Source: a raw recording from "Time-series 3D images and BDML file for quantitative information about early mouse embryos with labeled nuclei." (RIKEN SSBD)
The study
Fifteen living ICR mouse embryos with fluorescent histone H2B were imaged in 3D every 10 min for about 3.5 days from the pronuclear stage, to develop a method for segmenting nuclei. Eleven carry H2B-mRFP1; four, imaged under different conditions, carry H2B-mCherry.

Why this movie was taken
It is one H2B-mRFP1 recording from that collection, not chosen for any event. It shows one embryo (strain Jcl:MCH(ICR)) in culture, with no treatment recorded, by confocal fluorescence with a 20x oil lens. Grey is H2B-mRFP1, which marks chromatin (nuclei, mitotic chromosomes, polar-body chromatin); cell outlines are not labelled. The 11 frames are 8 h 20 min apart, 0 h to 83 h 20 min after imaging began (times inferred from file numbers; time since fertilisation unknown). Whole divisions can fall between frames, and single nuclei cannot be reliably followed. Each frame is a maximum projection of 51 planes 1.75 µm apart, so nuclei at different depths can overlap. Images are lightly smoothed and enlarged 4x to 0.2 µm per pixel; field 98 x 96 µm. Contrast is fixed (gamma 0.55, brightest spots clipped), without bleaching or drift correction.

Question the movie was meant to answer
The record states no biological question. Here: what can be seen of the number, size, shape, brightness and arrangement of labelled chromatin at each sampled time?

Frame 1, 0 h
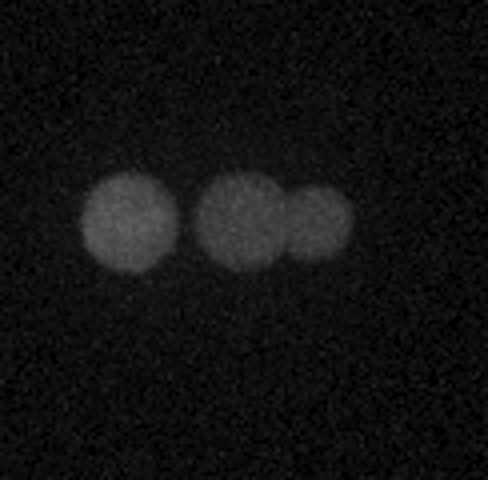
The embryo is a mouse zygote in culture, at the stage when the egg-derived and sperm-derived genomes still sit in separate pronuclei. H2B-mRFP1 is a histone that packages into nucleosomes, so it reports how much chromatin there is and how tightly it is packed; the cytoplasm, membranes and zona are unseen. In mouse zygotes generally, both pronuclei swell, replicate their DNA and approach each other. Their envelopes then break down, and the two chromosome sets come together in the first mitosis. Cleavage follows with little net growth, so cells become smaller and more numerous, and in a healthy embryo they go on to compact and form a blastocyst. The 83 h series samples that course too coarsely to catch most mitoses.

The embryo is now in interphase. It shows three smooth, dim, evenly labelled round bodies, about 20, 20 and 15 µm across, and no condensed chromosomes. Such diffuse signal fits decondensed chromatin, probably along with free nucleoplasmic histone. All three are most likely pronuclei, so the zygote may be triploid. The 15 µm body is about as bright as the large one it touches, whereas polar bodies in other embryos of this collection at 0 h are about 9 µm wide or less and several times dimmer than the pronuclei. The extra pronucleus could come from a second sperm or a retained polar-body genome, or one parental genome could be split between two envelopes; the label cannot tell these apart. An unusual polar body lying over the cell is less likely. The touching pair may be apposed or may merely overlap in depth.

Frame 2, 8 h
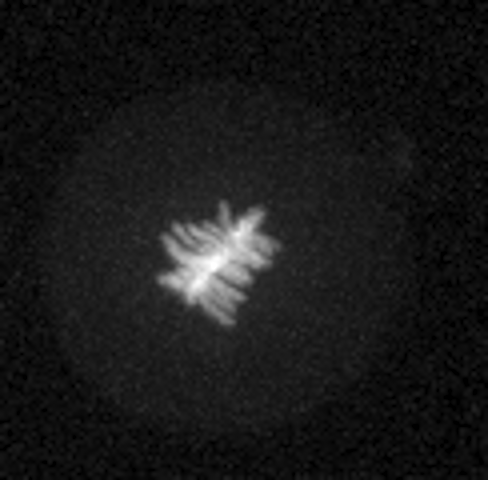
The zygote has entered its first mitosis. Its pronuclear envelopes have broken down, and the chromosomes have condensed and congressed into one plate, at metaphase or late prometaphase. The bright H2B-mRFP1 midline, about 20 to 23 µm long, has separate arms pointing out both ways, as expected for mouse telocentric chromosomes held at the plate by their end-placed centromeres. A bipolar spindle, unlabelled here, is presumably pulling sister kinetochores toward opposite poles. No sister sets have separated. Parental chromosomes cannot be told apart.

H2B-mRFP1 now also faintly fills a disc a little over 70 µm wide, the undivided cell. Free histone probably escaped from the nuclei when the envelopes opened, supporting the earlier guess of a nucleoplasmic pool.

All three interphase bodies have gone, as expected if each was a pronucleus that opened at the same mitotic entry and gave its chromosomes to the plate. This supports a third pronucleus and makes triploidy possible, although the chromosomes cannot be counted here. A separate, much fainter patch at the cell edge is probably polar-body chromatin.

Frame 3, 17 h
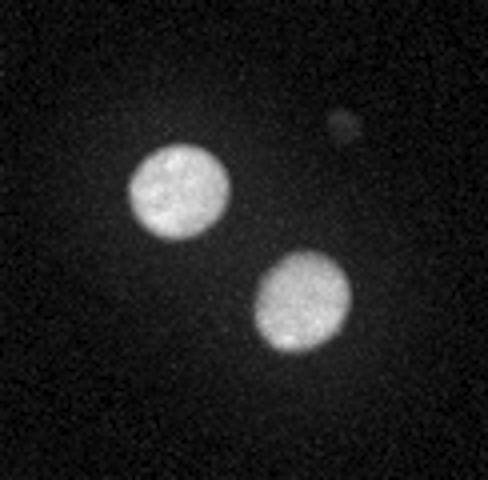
The embryo has completed its first mitosis and is back in interphase, presumably as a two-cell embryo, although unlabelled membranes leave cytokinesis unseen. The single plate has given way to two similar nuclei, each about 20 µm across and some 33 µm apart. They lie along a line roughly perpendicular to the old plate, as expected if a bipolar spindle drew the sister sets apart. No separate chromatin fragments suggest a lost chromosome.

The chromosomes have decondensed inside smooth nuclear outlines, with some brighter patches that are probably more compact chromatin. The nuclei outshine the original pronuclei, probably because more reporter has been made, matured or incorporated. The weaker cytoplasmic haze fits re-import of free histone into rebuilt nuclei.

A dim body about 7 µm wide, near the earlier edge patch, is probably polar-body chromatin; in size and faintness it matches polar bodies of other embryos in this collection and not the 15 µm body seen at 0 h. The two nuclei are roughly 8% wider than those of two other embryos at the same hour. Extra chromosomes could produce this, but so could a difference in age, so triploidy stays possible and unproven.

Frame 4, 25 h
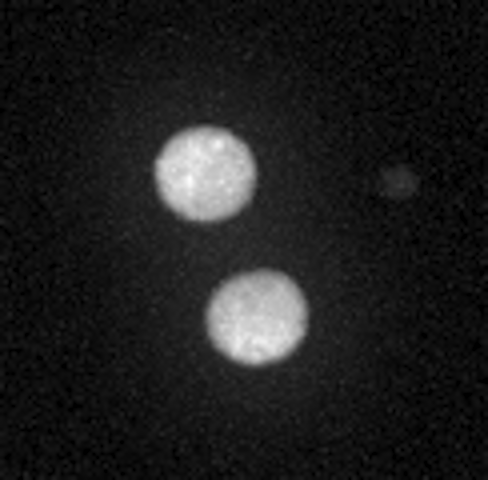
The embryo is still in its second interphase, with no nuclear division since the last frame. If the first mitosis ended soon after the 8 h metaphase, this cycle has lasted about 16 h. Mouse two-cell embryos normally have such a long cycle, with early DNA replication, a prolonged G2 and major activation of the embryo's own genome. H2B-mRFP1 shows none of these directly, and the two nuclei remain about 20 µm wide and similarly bright, with no condensed chromosomes. One has more discrete bright spots, possibly compact heterochromatin gathering into chromocentres, but projection could also produce this pattern.

The embryo has turned as a unit: the line joining the nuclei and the direction to the small dim body have both rotated by nearly 30°. This suggests the body is attached or held under the zona, strengthening its polar-body identity. It lies roughly perpendicular to the nuclear axis, probably near the unseen cleavage plane, where mouse polar bodies often sit.

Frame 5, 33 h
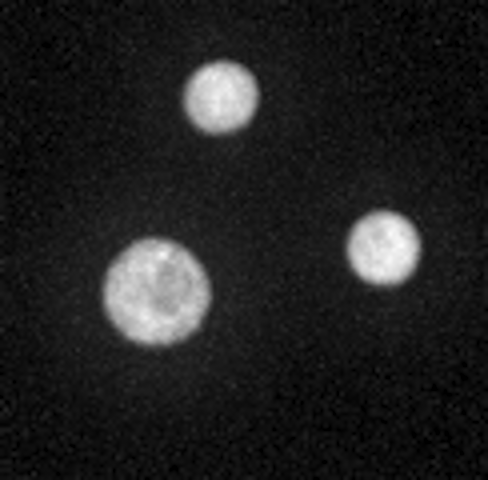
The embryo has become asynchronous: one of its two blastomeres has probably divided, while the other has not, making this presumably a three-cell embryo. Two matching nuclei, each about 15 µm across, now sit some 44 µm apart beside a single nucleus about 22 µm across. The small pair are probably sisters, already rounded and decondensed. Smaller nuclei are expected after a cell halves its cytoplasm and DNA content, and they may still be growing; their slightly brighter H2B-mRFP1 fits tighter packing.

The large nucleus matches the two-cell nuclei in size, so it is probably still in second interphase, about 25 h after the first metaphase. Its dim interior patch, edged by brighter chromatin, is probably an enlarged nucleolus, which excludes chromatin. Mouse sister blastomeres commonly divide out of step, but the true lag cannot be measured here, and delay or arrest remains possible.

The small polar-body candidate is not visible now; it may have faded or lie over or under a nucleus.

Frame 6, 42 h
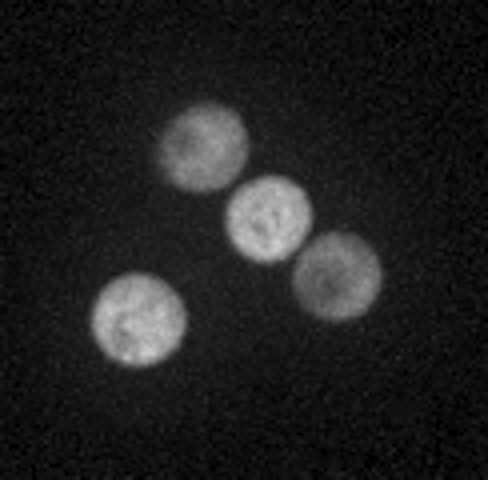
The embryo has most likely reached the four-cell stage: the lagging blastomere probably divided between frames, which argues against the arrest I had left open. The single 22 µm nucleus is gone, and four nuclei of similar size, about 18 to 19 µm across, are present. All four are in interphase, with smooth outlines and no condensed chromosomes. The earlier sisters, about 15 µm wide at 33 h, have probably grown by importing protein and decondensing. Dim patches inside the nuclei are probably nucleoli, which exclude chromatin.

Two nuclei are bright and sharp, two dimmer and blurrier. The dim pair probably lies deeper, where light is lost, though lower reporter content or looser chromatin could contribute. The lines joining each pair run nearly perpendicular, compatible with the tetrahedral packing common in mouse four-cell embryos; depth is not measured, and brightness does not establish sisterhood. The polar-body candidate remains unseen.

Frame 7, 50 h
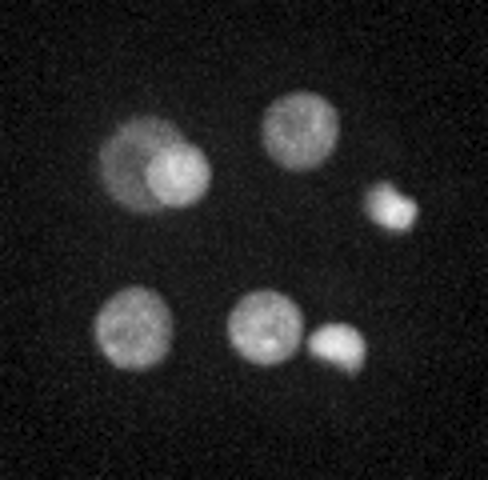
The embryo is passing asynchronously through its third cleavage, probably from four cells to seven. Seven chromatin bodies are now visible, and the simplest count is three divided blastomeres plus one undivided. The remaining large nucleus, about 19 µm across and dim, matches the four-cell nuclei, so it is probably still in its third interphase and perhaps lies deep.

Two compact, very bright, dented bodies about 10 µm wide and 30 µm apart are probably sister nuclei just out of mitosis. They look like late telophase or early interphase, when chromatin is still tightly packed and the new nucleus has not yet rounded up. Their matching size and brightness make dying cells or polar-body chromatin less likely.

Four round nuclei, three about 15 µm and one brighter at about 13 µm, are probably two older sister pairs that have decondensed and swollen to different extents. Sister pairing among them is uncertain. The nuclei are also more widely spread, as daughter cells take up new positions, but compaction cannot be judged without labelled membranes.

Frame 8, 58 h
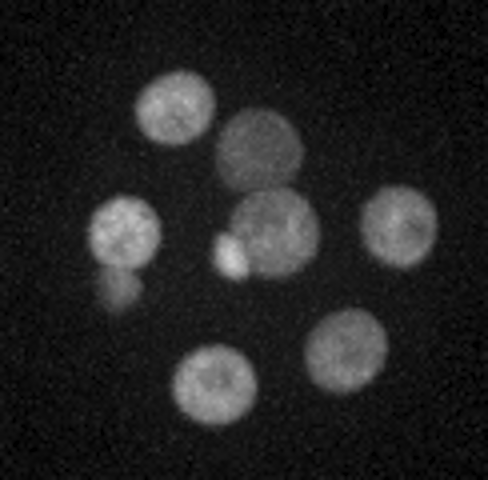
The embryo has probably completed third cleavage and begun the fourth, with one of eight cells newly divided. Seven round interphase nuclei, about 15 to 18 µm across, are visible with two compact bodies. The simplest count is seven undivided cells plus two newborn sisters, making nine, although these divisions were not seen.

No bright, dented bodies remain where the 50 h pair lay. They have probably decondensed into round nuclei, which supports late mitosis and argues against dying cells. Dim interior patches in several nuclei again suggest nucleoli.

The compact bodies are about 23 µm apart: one is bright and elongated, about 7 by 10 µm, the other dimmer and blurrier, about 9 µm. If sisters, they probably differ in depth. Alternatively, the bright body is an edge-on metaphase plate and the dim one polar-body chromatin, making eight cells; a micronucleus or dying cell also remains possible.

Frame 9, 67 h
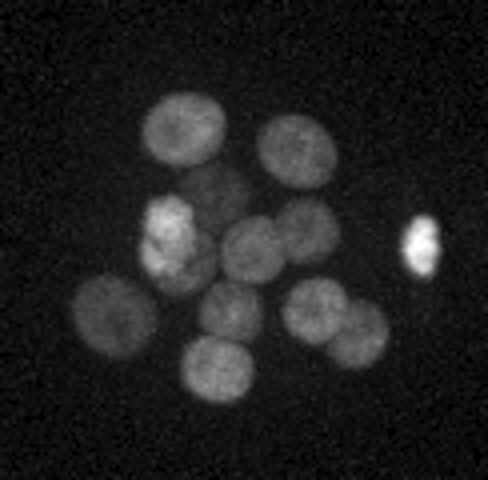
The embryo is partway through its fourth cleavage, dividing out of step between 8 and 16 cells. Eleven round interphase nuclei are visible with two much brighter, condensed bodies; if each body is one cell, the count is about 13. Eight nuclei are only about 12 to 14 µm across, as expected for daughters of recent divisions. Three at about 15 to 17 µm may be undivided eight-cell nuclei or older, regrown daughters.

The outlying bright body, about 7 by 12 µm, has the size and shape of a metaphase plate seen edge-on. It is, however, nearly eight times as bright as a typical interphase nucleus here, whereas condensed chromatin in two well-developing embryos of this collection reaches only about three to four times. A cell arrested in mitosis or dying with compacted chromatin is therefore about as likely. The other body, about 10 by 16 µm with a lumpy outline and a notch, could be a tilted plate or overlapping, separating sister sets. At about 51 µm apart they are unlikely to be sisters.

The 58 h compact bodies have probably decondensed, favouring newborn sisters, but rearrangement prevents tracking. Several nuclei now overlap centrally, which could reflect compaction or inner cells, or just depth.

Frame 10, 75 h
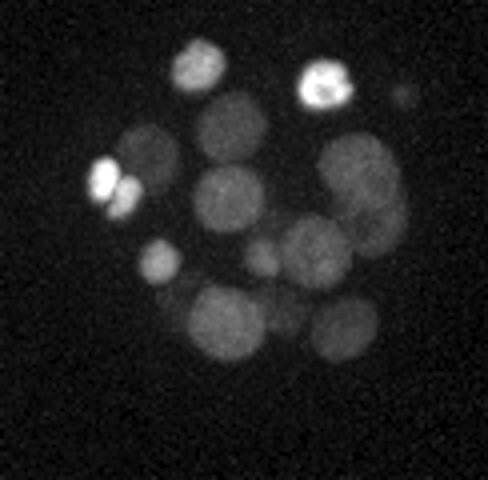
The embryo is near the end of its fourth cleavage, at roughly 15 cells, and some of its condensed chromatin now looks abnormal. Two bright, elongated masses at its edge lie about 5 to 6 µm apart with their long sides facing, as sister sets do in anaphase. A neighbouring body, about 11 µm across, is very bright with a dim centre, like a metaphase or prometaphase ring seen along the spindle axis. Both the ring and the brighter of the two masses are at least nine times as bright as a typical interphase nucleus, however, while mitotic chromatin in two well-developing embryos of this collection reaches three to four times. The paired masses are also unequal, one at least 1.5 times as bright as the other. Cells arrested in mitosis, or dying with compacted, fragmenting chromatin, are therefore at least as likely as normal divisions.

About ten or eleven interphase nuclei, mostly 13 to 15 µm wide, are visible, a few very faint and probably deep. Two compact bodies, each about 8 µm and 21 µm apart, may be newborn sisters. A smoother one of about 10 µm may be a young nucleus, although it too is over five times the interphase level and could be dying. The faint 5 µm outlying body could be the polar-body candidate again, or a fragment.

The embryo is slow. Two others in this collection show roughly 20 to 25 nuclei at the same hour, one of them already ringed around what looks like a cavity. A cavity cannot be judged here without membranes.

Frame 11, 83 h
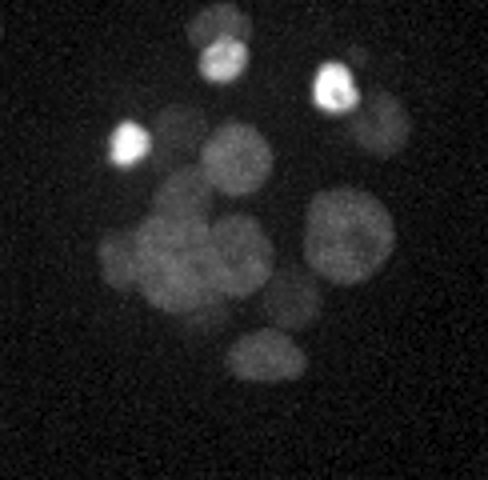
The embryo has made little clear progress, and some of its cells have probably stopped dividing or died. It holds about 11 to 13 interphase nuclei, overlapping and often faint, plus three bright condensed bodies, so it is probably still near 16 cells.

Three bright bodies of about 8 to 10 µm sit in the same arrangement as the 75 h ring, presumed anaphase pair and presumed young nucleus. The ring body lies within about 2 µm of its former place and keeps its shape and off-centre dim hole; the former young nucleus also keeps its outline, about 5 µm away. They are very probably the same bodies, condensed for over 8 h. The second mitosis of mouse embryos lasts about 60 to 80 min [PMC5575289], so an ordinary metaphase or a young nucleus no longer fits; they are more likely arrested or pyknotic, perhaps excluded at the embryo's edge. Where the pair lay there is one compact body, and no two reforming sister nuclei can be identified, which makes a normal anaphase doubtful; its identity is less certain. The smaller compact pair is no longer distinct, favouring decondensed newborn sisters.

One nucleus is about 18 µm wide, larger than most. It may be polyploid after failed division, or two overlapping nuclei. An oval nucleus at the periphery, about 16 by 10 µm, could be flattening in an outer, trophectoderm-like cell. No cavity can be established. The tiny faint body near the ring's position again fits a polar-body remnant.

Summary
An early mouse embryo divides its large egg cytoplasm with little net growth. Chromatin condenses, segregates, then decondenses into nuclei that generally get smaller as cells multiply.

The zygote was in interphase at 0 h, with three dim bodies, most likely all pronuclei. At 8 h the chromosomes were on one mitotic plate. By 17 h two nuclei had formed, and both remained undivided at 25 h, consistent with the normally long two-cell cycle. The blastomeres then fell out of step, with probably three cells at 33 h, four at 42 h, seven at 50 h and eight or nine at 58 h. Fourth cleavage was under way at 67 h (about 13 cells), and the embryo held roughly 15 at 75 h, fewer than two other embryos of the collection at that hour (roughly 20 to 25 visible nuclei).

Little progress was clear by 83 h. About 11 to 13 dim interphase nuclei remained with three condensed bodies, at least two of which had probably stayed condensed since 75 h, so some cells had probably arrested or died. A blastocyst cannot be established without seeing membranes or a cavity.

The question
The movie answers it partly. Number, size and shape are clear from 0 to 42 h: three bodies, one plate (8 h), two nuclei (17 and 25 h), three (33 h), then four (42 h). Interphase diameters fall from about 20 µm to mostly 12 to 15 µm by 67 and 75 h, although 83 h includes one at about 18 µm. Nuclei brighten after the first mitosis and are dim by 83 h, while condensed chromatin stays very bright; depth and uncorrected bleaching limit comparison. Nuclei spread out, then overlap centrally from 67 h, making later counts approximate. Lineage, exact mitotic timing and the nature of several late condensed bodies remain unresolved.

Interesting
1. Three pronucleus-like bodies at 0 h. The 15 µm body matches its large neighbour in brightness, unlike the small, much dimmer polar bodies of other embryos, and it vanished with the others by 8 h, so the zygote may have been triploid. Moderate confidence in a third pronucleus, low to moderate in triploidy: one parental genome could have been split, and one plate and two daughters fit either ploidy. The faint body seen later is probably a separate polar body. Chromosome or centromere counts, with a membrane label, would test it.

2. Three bright bodies near the embryo's edge at 83 h. One keeps the shape and dim hole of the 75 h ring and another the outline of the 75 h smooth body, far longer than a normal mitosis, and the brightest are at least nine times the interphase level, against three to four in two other embryos. They are probably arrested or dying cells, perhaps excluded from the embryo. Fairly high confidence that at least two are abnormal, low on the cause. Tracking the original 10-min 3D frames, then staining for phospho-H3, cleaved caspase-3 and membranes, would separate arrest from death.

3. A nucleus about 18 µm wide at 83 h, among mostly smaller ones. It could be polyploid after failed division. Low confidence, since nuclei may overlap. The z-stack, volume-integrated DNA stain and backward tracking would test it.

